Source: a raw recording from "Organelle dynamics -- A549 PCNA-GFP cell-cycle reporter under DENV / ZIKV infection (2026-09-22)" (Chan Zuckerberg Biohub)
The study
A549 human lung adenocarcinoma cells, endogenously tagged with PCNA-GFP, were left uninfected or given dengue or Zika virus at MOI 5 (70,000 cells seeded per well) and imaged in 3D on the mantis label-free and light-sheet microscope. The collection follows organelle and cell-cycle dynamics under infection, with 28 fields filmed per condition for this marker.

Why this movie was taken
It is one field of the dengue well, not chosen for what it shows; it may be uneventful. Left: PCNA-GFP fluorescence (white), a reporter of S-phase DNA replication foci. Right: label-free phase of the same field, one plane. No channel reports which cells are infected. There are 91 frames, 30 min apart, from 3 to 48 h after infection, so virus was added before filming; 0.227 µm per pixel. Fluorescence is a projection that may not span the full cell depth, shown at fixed contrast with gamma 0.55; the brightest parts can saturate. Bleaching, drift and focus are uncorrected. Fields of one well can overlap, so they are not independent replicates. Uninfected (C2) and Zika (C4) movies share this format.

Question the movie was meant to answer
How, if at all, do PCNA signal, cell-cycle behaviour and cell appearance change over time in a culture exposed to dengue virus?

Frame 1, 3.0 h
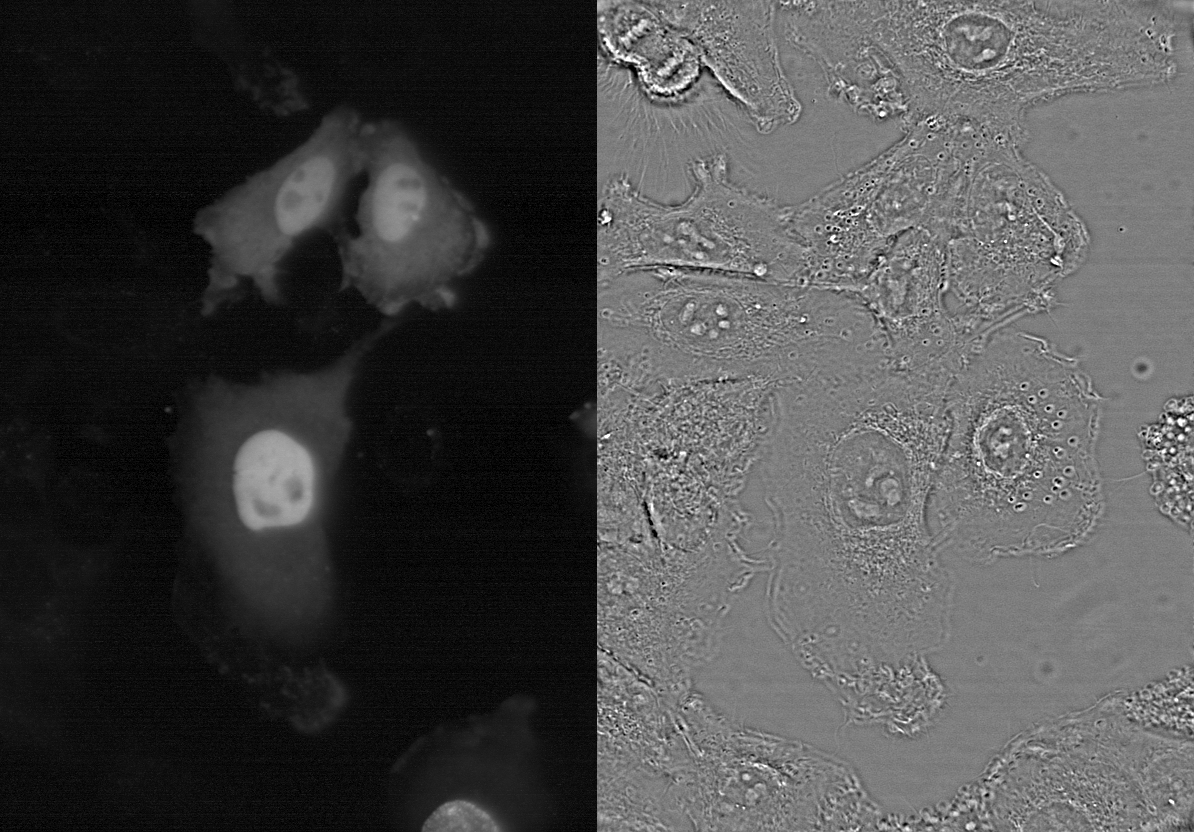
These are A549 lung carcinoma cells, spread and still cycling 3 h after dengue virus was added. PCNA is the sliding clamp that encircles DNA and holds polymerases on it. It is known to be diffuse in the nucleoplasm in G1 and G2, to gather into foci at replication sites in S phase, and to disperse through the cell in mitosis. Dengue is an RNA virus that replicates on ER membranes in the cytoplasm, so any effect on PCNA would probably be indirect, through cell-cycle control, stress or death.

Only about four cells carry clear PCNA-GFP, while phase shows many more, so the reporter covers a minority. The large central cell concentrates PCNA in its nucleus, smooth except where nucleoli exclude it, which suggests G2 or late G1 rather than active S phase. Two adjacent cells above have dimmer nuclei and relatively more cytoplasmic signal, perhaps sisters in G1. The nucleus at the bottom edge is granular, possibly from replication foci. An unlabelled cell at the upper left is in late anaphase or telophase, with two separated chromosome plates and retraction fibres anchoring it, so division continues. Some cells contain vacuoles or droplets, but with no infection marker and so early a time, these cannot be attributed to virus.

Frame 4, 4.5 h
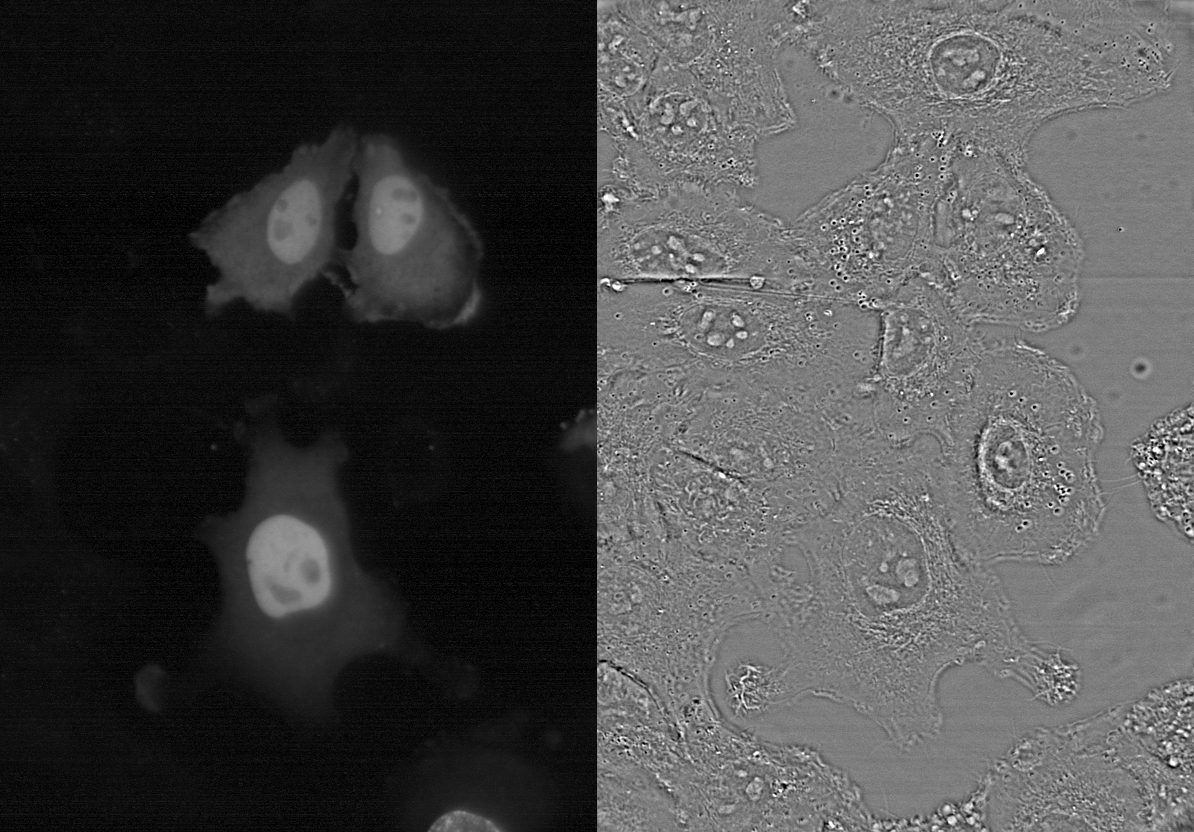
The anaphase/telophase cell at the upper left has finished dividing. Within half an hour its rounded halves had flattened back onto the substrate, and nuclei with distinct nucleoli are now visible there, so mitotic exit and rRNA-gene reactivation appear normal.

The large PCNA-positive cell is migrating away from the pair. Its nucleus has advanced nearly one nuclear length, while its long rear tail thinned and then withdrew between 3.5 and 4 h. At the front, the single ruffling lobe narrowed, gave way to a ruffle on one flank, and is now two ruffled tips on narrow stalks. Probably local Rac-driven actin assembly is shifting between competing fronts while myosin contraction pulls in the rear. The faint PCNA-GFP in these ruffles is likely cytosolic protein in thick, folded membrane.

Its nuclear PCNA stays smooth, with no replication foci appearing, and the pair is also largely smooth, so none shows a clear S-phase entry. Nothing here points to a dengue effect; migration and division are normal A549 behaviour.

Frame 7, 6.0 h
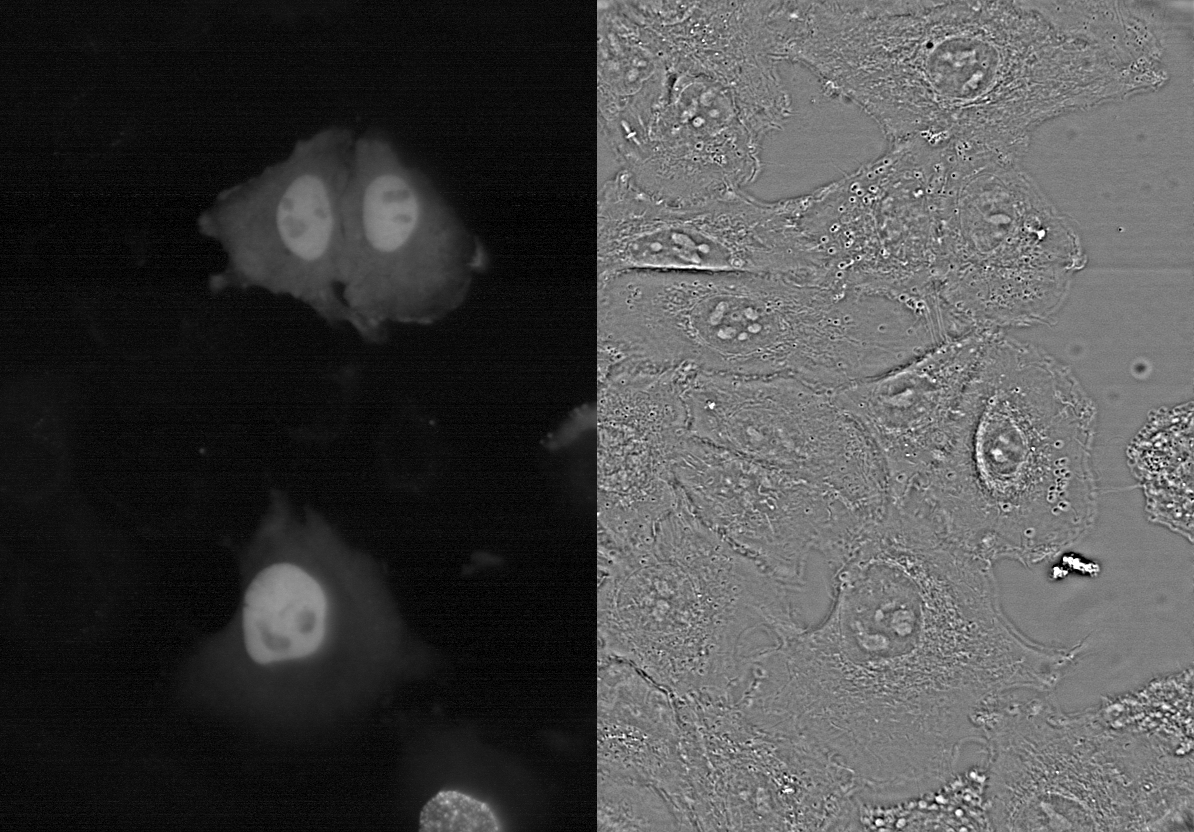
The cell whose nucleus lies at the bottom edge is replicating its DNA. As more of this nucleus enters the field, its PCNA resolves into many spots with a bright rim, as expected when clamps load at clustered replication forks. This strengthens the earlier suggestion of S phase. The rim and the brighter spots fit mid to late S rather than early S, because in HeLa cells foci shift to the nuclear periphery as S phase advances [PMC3447815], though the nucleus here is cut off.

The large PCNA-positive cell keeps migrating. By 5 h a broad lamella had filled the space between its two ruffled tips, so actin-driven protrusion apparently merged into one front. Its nucleus moved about half a length, mostly before 5.5 h. The tail tapered to a spike at 5.5 h and shortened by 6 h, probably through adhesion release and myosin contraction.

The paired cells spread across most of the gap between them. Their nuclei, like the migrating cell's, stay smooth, so none has visibly entered S phase. No cell-cycle block or death attributable to dengue is evident.

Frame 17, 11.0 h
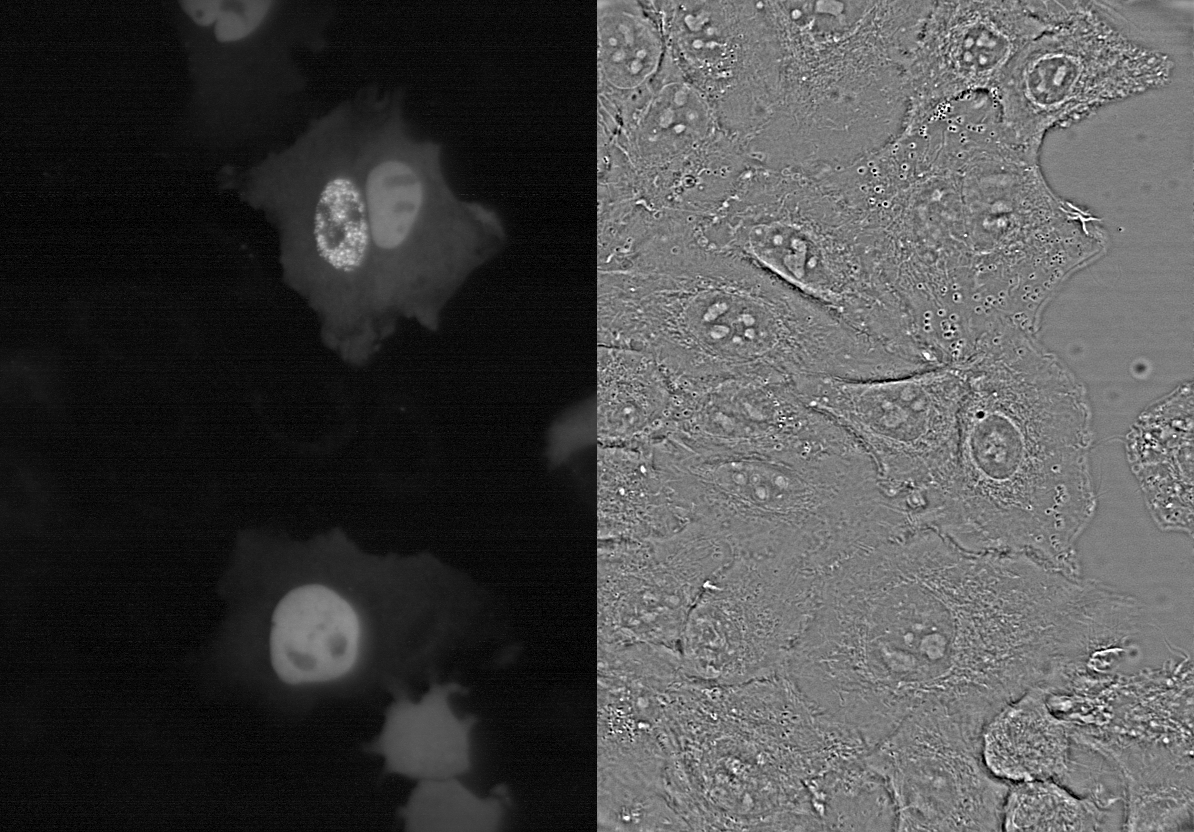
The PCNA-labelled cell at the bottom edge finished replicating and then divided. By 7–7.5 h its foci had given way to fewer, coarser patches, typical of late-replicating heterochromatin. PCNA was smooth by 8 h, as clamps unload in G2, and stayed so at 10 h. By 10.5 h the cell had rounded and PCNA filled it except for a dark band, the metaphase chromosomes, so the nuclear envelope had broken down. By 11 h it was two compact daughters. G2 therefore lasted about 2–2.5 h, close to the 2 h measured in HeLa cells [PMC3447815].

Unlabelled cells divided too. Two rounded cells at 6.5 h had flattened by 7 h, a cell furrowing at 8 h was two by 8.5 h, and a blebbing pair formed at the lower left by 8.5 h. Division is thus frequent across the culture.

The left cell of the labelled pair entered S phase abruptly, its nucleus smooth at 9.5 h but full of foci by 10 h, probably as CDK activity fired origins. Its neighbour stays smooth although their nuclei now abut, which argues against a shared cytoplasm but does not exclude it. The large cell has slowed and shows no foci, leaving G1 or G2 unresolved.

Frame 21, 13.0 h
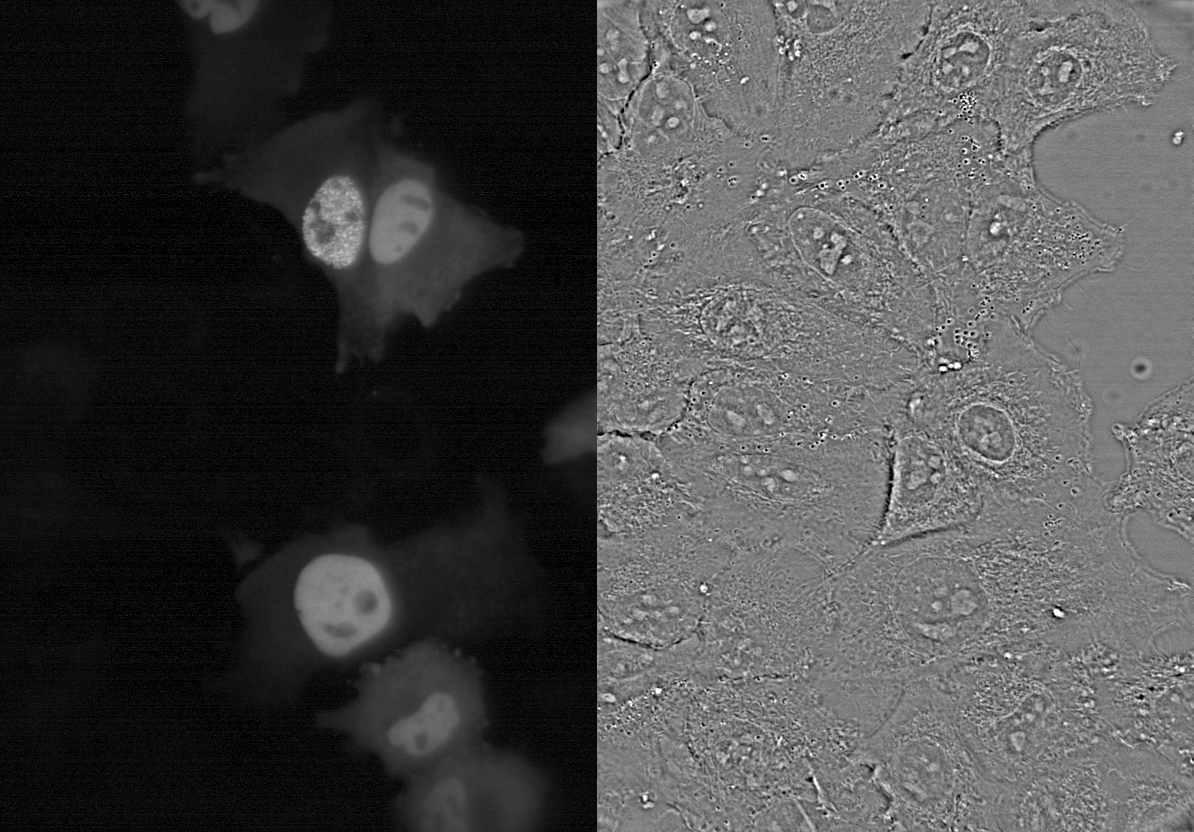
The two cells at the bottom edge are confirmed as daughters re-entering interphase. PCNA filled each cell uniformly at 11 h, but by 11.5 h the upper daughter has a small nucleus brighter than its cytoplasm. That nucleus enlarges by 13 h as the cell flattens, with dark areas, probably nucleoli, excluding PCNA. The new nuclear envelope is therefore probably closed and importing PCNA while chromatin decondenses. The smooth signal fits early G1, before clamp loading.

The left cell of the pair is still replicating, its foci finer and more densely packed than at 11 h but not yet coarse, late-S patches. Its neighbour remains smooth. The nuclei have separated, and a boundary now runs between a dimmer and a brighter cytoplasm, so these are probably two cells rather than one binucleate cell.

The neighbour's edge ruffle grew until 12.5 h, then flattened by 13 h. The large cell, also ruffling transiently, still shows no foci after 10 h of filming, so long G1 or arrest are both possible; dengue cannot be implicated.

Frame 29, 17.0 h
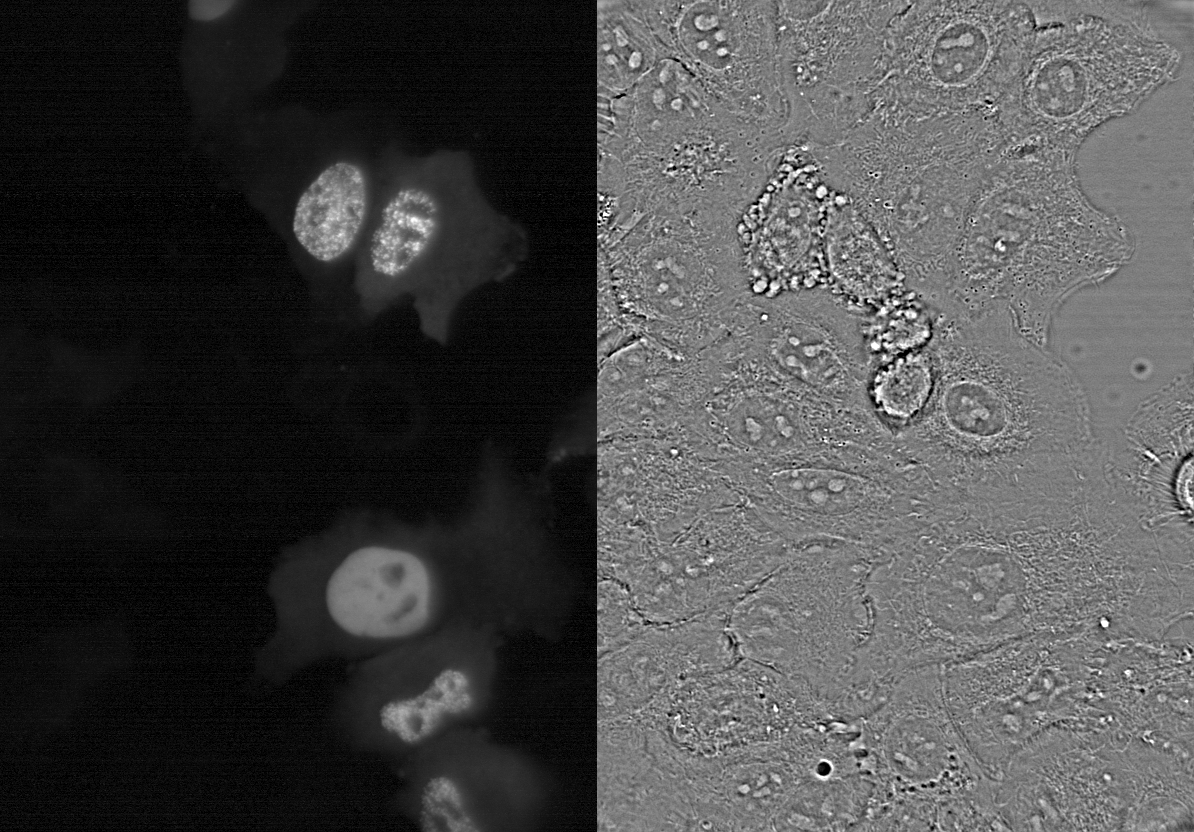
Three labelled cells have entered S phase in turn. The upper daughter of the bottom cell is smooth at 14 h but full of foci by 14.5 h, so its G1 lasted only about 3.5 h after the division at 11 h. The lower daughter turns granular faintly at 15.5 h and clearly by 16 h, roughly an hour later, so sisters born together license and fire origins on nearly but not exactly the same schedule. The upper nucleus is waisted, a shape it took soon after mitosis, so a constricted nucleus can still start replication.

The right cell of the PCNA-labelled pair is smooth at 16.5 h but holds bright foci by 17 h, about 7 h after its neighbour. The left nucleus is still replicating, so its S phase already exceeds 7 h. Different entry times further support two separate cells. The large cell remains smooth.

Four unlabelled cells also divided. Metaphase cells with visible chromosome plates at 13.5 and 14 h were each two cells half an hour later; another rounded at 15.5 h and was two by 16 h, and its neighbour rounded at 16.5 h and split by 17 h. The large blebs on these last two pairs probably reflect cortical contractility at mitotic exit, though early death is not excluded. Cells exposed to dengue are still entering both S phase and mitosis.

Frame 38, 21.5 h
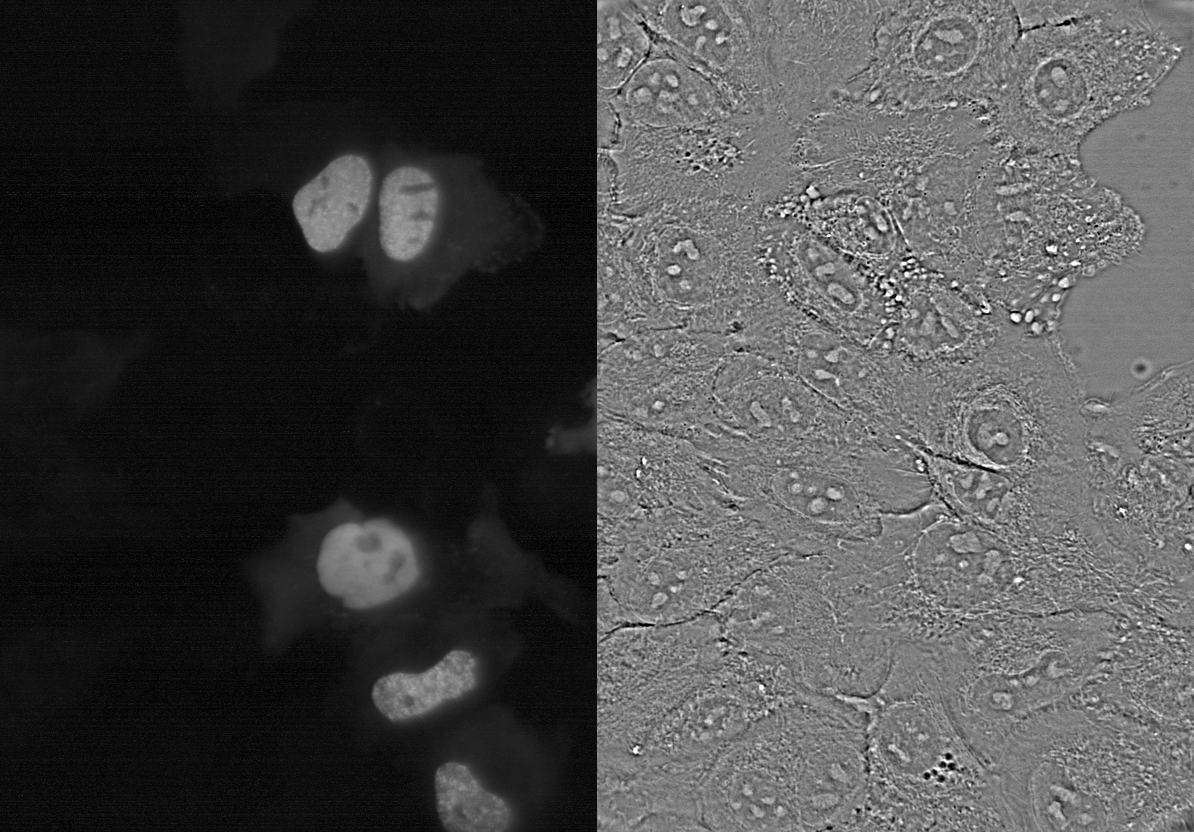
All four cells that entered S phase are still replicating, though their patterns now differ. In the left cell of the PCNA-labelled pair, bright foci persist through 19 h and then fade to faint granules by 20–21 h. Its nucleus never becomes as smooth as the large cell's, so the cell has probably passed to a sparser stage of replication rather than reached G2; its S phase already exceeds 11 h. Its neighbour's bright, coarse spots at entry became finer and more evenly packed, as they did earlier in the left cell. Both sister nuclei at the bottom stay granular, and the upper one fills out and loses much of its waist, consistent with continuing S phase.

The large cell has shown no foci in 18.5 h. Its nucleus becomes notched by 21 h as its cytoplasm retracts, probably from cytoskeletal forces.

The blebbing unlabelled daughters flattened and now show clear nucleoli, so mitotic exit fits better than death; the upper pair took several hours longer to lose its blebs. At the free edge, the right PCNA cell withdrew a protrusion, and bright blebs or vesicles appeared there at 21.5 h. Since it is in S phase, this is probably local retraction, not mitotic rounding, and cannot be tied to dengue.

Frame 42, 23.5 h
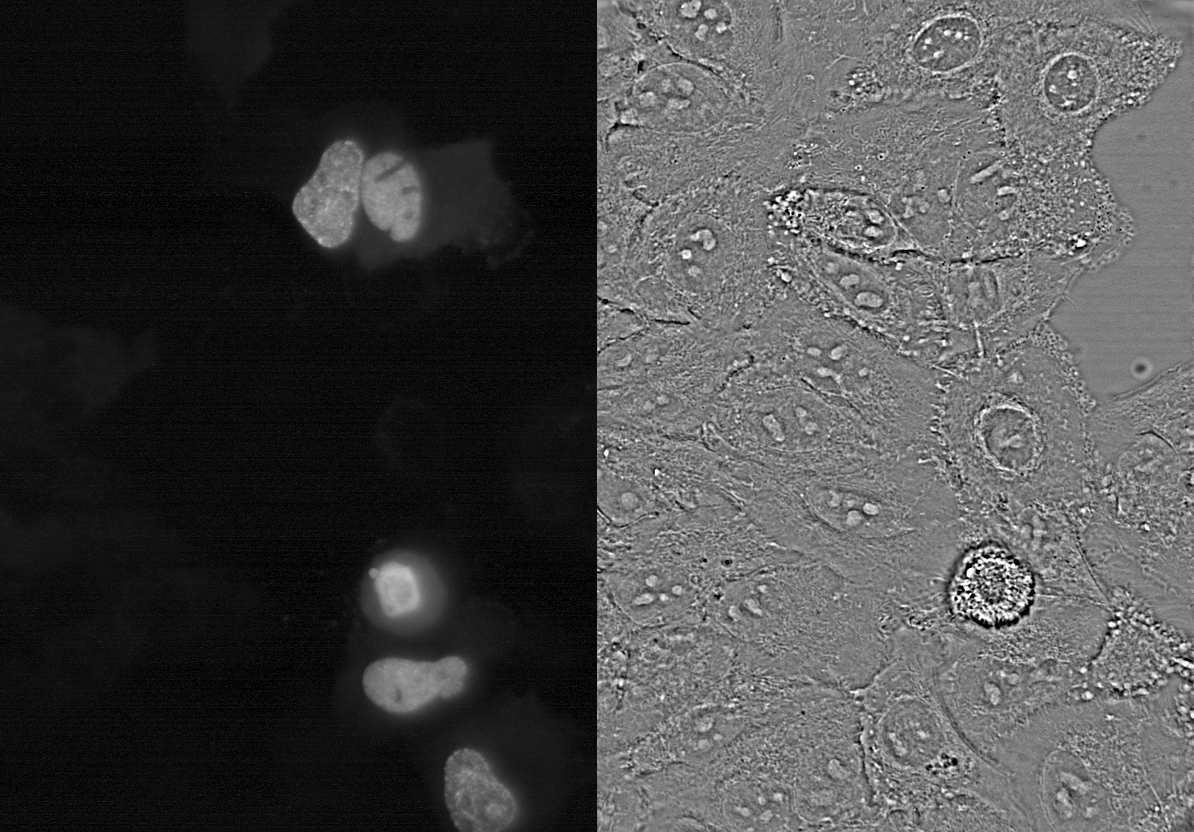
The large PCNA-positive cell is dying, probably by apoptosis. It is still spread at 22.5 h, but by 23 h it has rounded and blebbed around a shrunken, lobed nucleus. By 23.5 h that nucleus is smaller and brighter at its rim, with a small fragment beside it. Mitosis would have dispersed PCNA through the cell; here most stays in the collapsing nucleus, suggesting chromatin condensation. Its earlier notching and retraction may have been early signs. With no infection marker, dengue, prior damage and light stress all remain possible.

The left nucleus of the pair shows coarse, partly peripheral foci, typical of late S, more than 13 h after it began replicating. The upper bottom sister lost its foci between 22.5 and 23 h and stays smooth, so it has probably finished an S phase of about 8 h, while the lower sister keeps foci and patches: the two have drifted apart. The right pair nucleus has become only gradually smoother, so its stage is unclear.

An unlabelled cell at the left edge was in metaphase at 22 h and two cells by 22.5 h, and another at the opposite edge rounded by 23 h, probably in mitosis, so division continues alongside this single clear death.

